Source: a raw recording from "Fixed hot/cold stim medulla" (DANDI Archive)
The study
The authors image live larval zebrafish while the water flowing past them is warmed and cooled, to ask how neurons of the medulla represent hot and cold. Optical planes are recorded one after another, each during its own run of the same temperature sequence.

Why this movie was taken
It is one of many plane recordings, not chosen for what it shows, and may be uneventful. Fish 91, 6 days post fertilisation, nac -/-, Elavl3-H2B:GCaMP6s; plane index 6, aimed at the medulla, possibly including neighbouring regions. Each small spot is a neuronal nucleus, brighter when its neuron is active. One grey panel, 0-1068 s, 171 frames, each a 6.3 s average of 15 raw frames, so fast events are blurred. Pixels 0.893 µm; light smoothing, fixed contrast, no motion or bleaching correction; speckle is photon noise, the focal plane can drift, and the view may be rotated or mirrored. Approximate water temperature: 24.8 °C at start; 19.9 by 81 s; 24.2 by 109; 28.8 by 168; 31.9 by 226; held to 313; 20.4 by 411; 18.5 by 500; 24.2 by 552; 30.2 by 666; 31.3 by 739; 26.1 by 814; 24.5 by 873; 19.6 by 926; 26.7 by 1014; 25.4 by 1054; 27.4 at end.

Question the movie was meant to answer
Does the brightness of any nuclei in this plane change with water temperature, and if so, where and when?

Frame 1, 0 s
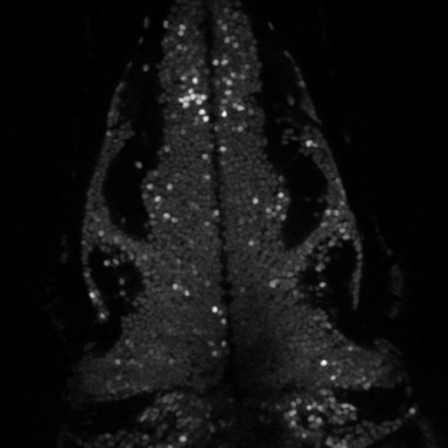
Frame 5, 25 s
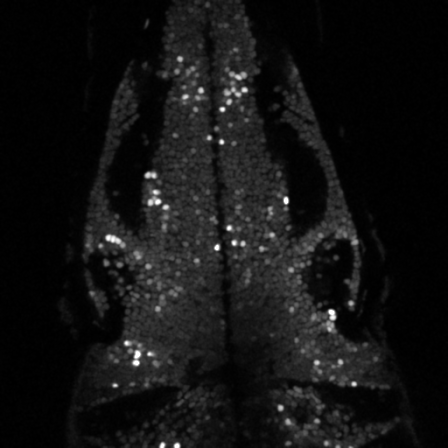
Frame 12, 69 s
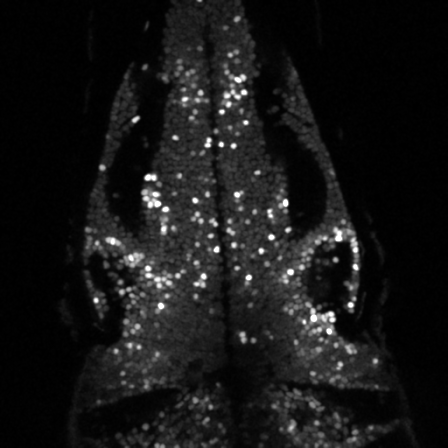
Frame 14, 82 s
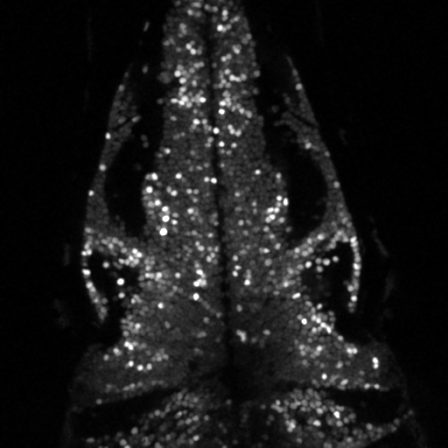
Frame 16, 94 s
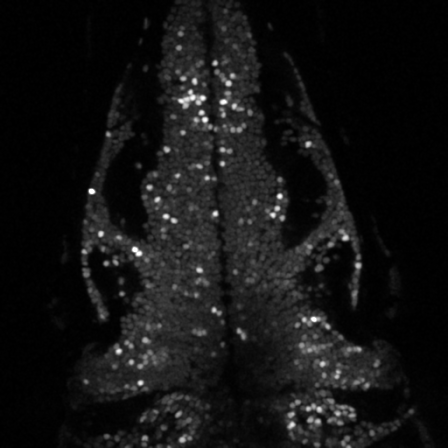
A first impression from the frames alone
Bilateral pairs of neurons lit in warm water have a mild-water comparison frame: candidate warm-responsive cells. Seen: a small pair on one side (176, 182, 214, 239, 302, 660, 697 s) and a pair opposite (182, 239, 660, 697 s) are bright in both heat episodes. The first frame (24.8 °C) appears to share this depth: the isolated nucleus inside the lateral neuropil pocket and the hindbrain outline look the same at 0 and 182 s. These pairs are not bright at 0 s. My summary said hot-depth cells could not be compared with cooler water, and this frame partly removes that obstacle. Inference: they could be warm-responsive, or driven by the movement that warming provokes. A single mild frame is weak evidence.

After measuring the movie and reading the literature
Few hindbrain neurons brighter in warm water
Two touching neurons on one side of one young zebrafish's hindbrain were bright in nearly every well-matched warm-water image and dark at about 24 °C in a second recording, but whether heat itself or the movement it provokes drives them was not tested, and the claimed matching pair on the other side is at most one neuron.

What is missing comes first. There is no movement record, the exact cells were never seen in heat and in mild water within one recording at equally good depth, and the two recordings could not be compared at one shared temperature. The cause is therefore untested.

The claim was that pairs of hindbrain nuclei on both sides light in warm water, with the first frame as a mild control. I matched depth by the dim texture around each nucleus, excluding the nucleus.

On the right, two touching nuclei stand out in both heat episodes. The lower one exceeds its highest mild value in 21 of 22 well-matched hot frames and the upper in 29 of 29, one narrowly. The mild values come from the plane-8 recording of the same fish, which drifts through this depth at 24.0 to 24.6 °C; there the lower nucleus is dark in 11 of 11 matched frames. When hot and mild frames match equally well, the separation holds for 21 of 22 and 17 of 20; with looser matching it falls to 16 of 20 and 12 of 22. Same-temperature comparisons within a recording produced no gap larger than 0.67, against 1.76 and about 1.1 for the pair.

On the left there is no stable pair. One nucleus flares at 176-188 s and is dim in 11 of 13 later matched hot frames; its neighbour is brighter in 14 of 14 hot frames than in mild, but with only four mild frames. The first frame is a rough control, off by about two to three micrometres or more.

Several results count against a heat signal. The pair is dark at 30.5 °C during cooling in frame 120. Its brightness in heat follows overall hindbrain activity better than temperature. Two other nuclei show the opposite split, bright in mild and dark in heat, so changes between recordings of this size occur. The second heat episode alone separates the upper nucleus by only 0.06. A stricter first screen found none of 52 hot cells. Six-second averaging could turn repeated movement bouts into apparently steady light.

In one movie of another fish, four of five chosen medial nuclei rise in heat and fall at 24-25 °C at matched depth; the clearest has rho 0.84 with temperature. That supports the kind of cell, not this pair.

The record reports no such cells and no paper of the dataset was found. Heat-related, motor and mixed hindbrain neurons are known (PMC10310322). I keep a narrow conclusion: one warm-associated pair on one side of one fish, of a known kind, cause unknown.

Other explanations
(a) Warm-evoked movement or arousal. For: among hot frames R1 and R2 follow overall active area (rho 0.68, p=0.0005; 0.50, p=0.006) more than temperature (0.43, p=0.048; 0.28, p=0.15). Against: in plane-8 frame 23 many neighbours light and the pair stays dark, one event only. About 0.40, against 0.30 for direct heat drive (inference).
(b) Focus shift. For: heat moves the plane; best mild NCC (0.74-0.79) is below best hot (0.85-0.92); the separation weakens with looser matching (R2 12 of 22). Against: equal-match comparison still separates. About 0.18.
(c) Change between the two recordings unrelated to temperature. For: reciprocal cells exist. Against: main frame 1, same recording, is dark, at approximate depth. About 0.12.
(d) Left group as a mirror pair. Against: nuclei change, L1 falls in hot water, L1 and L2 light together in plane-8 frame 23 at about 24.6 °C (5.4, 2.8). Rejected as a pair; L2 alone remains possible.
(e) Display or averaging. Saturated pixels stay below 0.3% in the frames checked and brightness is normalised locally. The 6.3 s averages blur brief bouts into seemingly steady light, so "sustained" is not shown; they also mix depths within a frame during drift, as in plane-8 frame 23. Contrast is set per movie, but ratios to local background were used after undoing gamma. No projection is involved; excerpting did not create the difference.

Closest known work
Nearest opened: PMC10310322 (passages; MINE, eLife 2023): nuclear GCaMP6s two-photon imaging in larval zebrafish with laser heat and tail tracking; reports temperature, behaviour and mixed-selectivity neurons, with heating-rate and cold-excited classes in the hindbrain and linear neurons in posterior and medial hindbrain. Same: heat-related hindbrain cells. Differs: laser heat, behaviour recorded. What is left as new here is only the location of one pair in one fish under water-flow warming. PMC12151342 (passages): mixed temperature and motor neurons, same heat-or-movement ambiguity. PMC5985529 and PMC10849091: not in the open collection, known by title and citation only. PMC13121368 (passages): acoustic activity mapping, no warm-cell result seen in what was read.

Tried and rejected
Frame 1 as sole control: depth off. Planes 2 and 10: no depth overlap. A strict persistence screen found 0 hot cells of 52 and 3 mild entries of 44; it used a smaller patch and a loose depth limit, and I replaced it with the best-matched-frames screen, a change made after seeing the result. My first version said the left side wholly failed; a check shows L2 separates in 14 of 14 hot frames, so that was narrowed. Cold water: no depth-matched cold frames for the pair. Nucleus 214,214 looks bright in hot and cold and dimmer at 24 °C, but cold depth match is 0.72 or less. Movement could not be recovered from 6.3 s averages. Homology with fish-88 cells was not established.

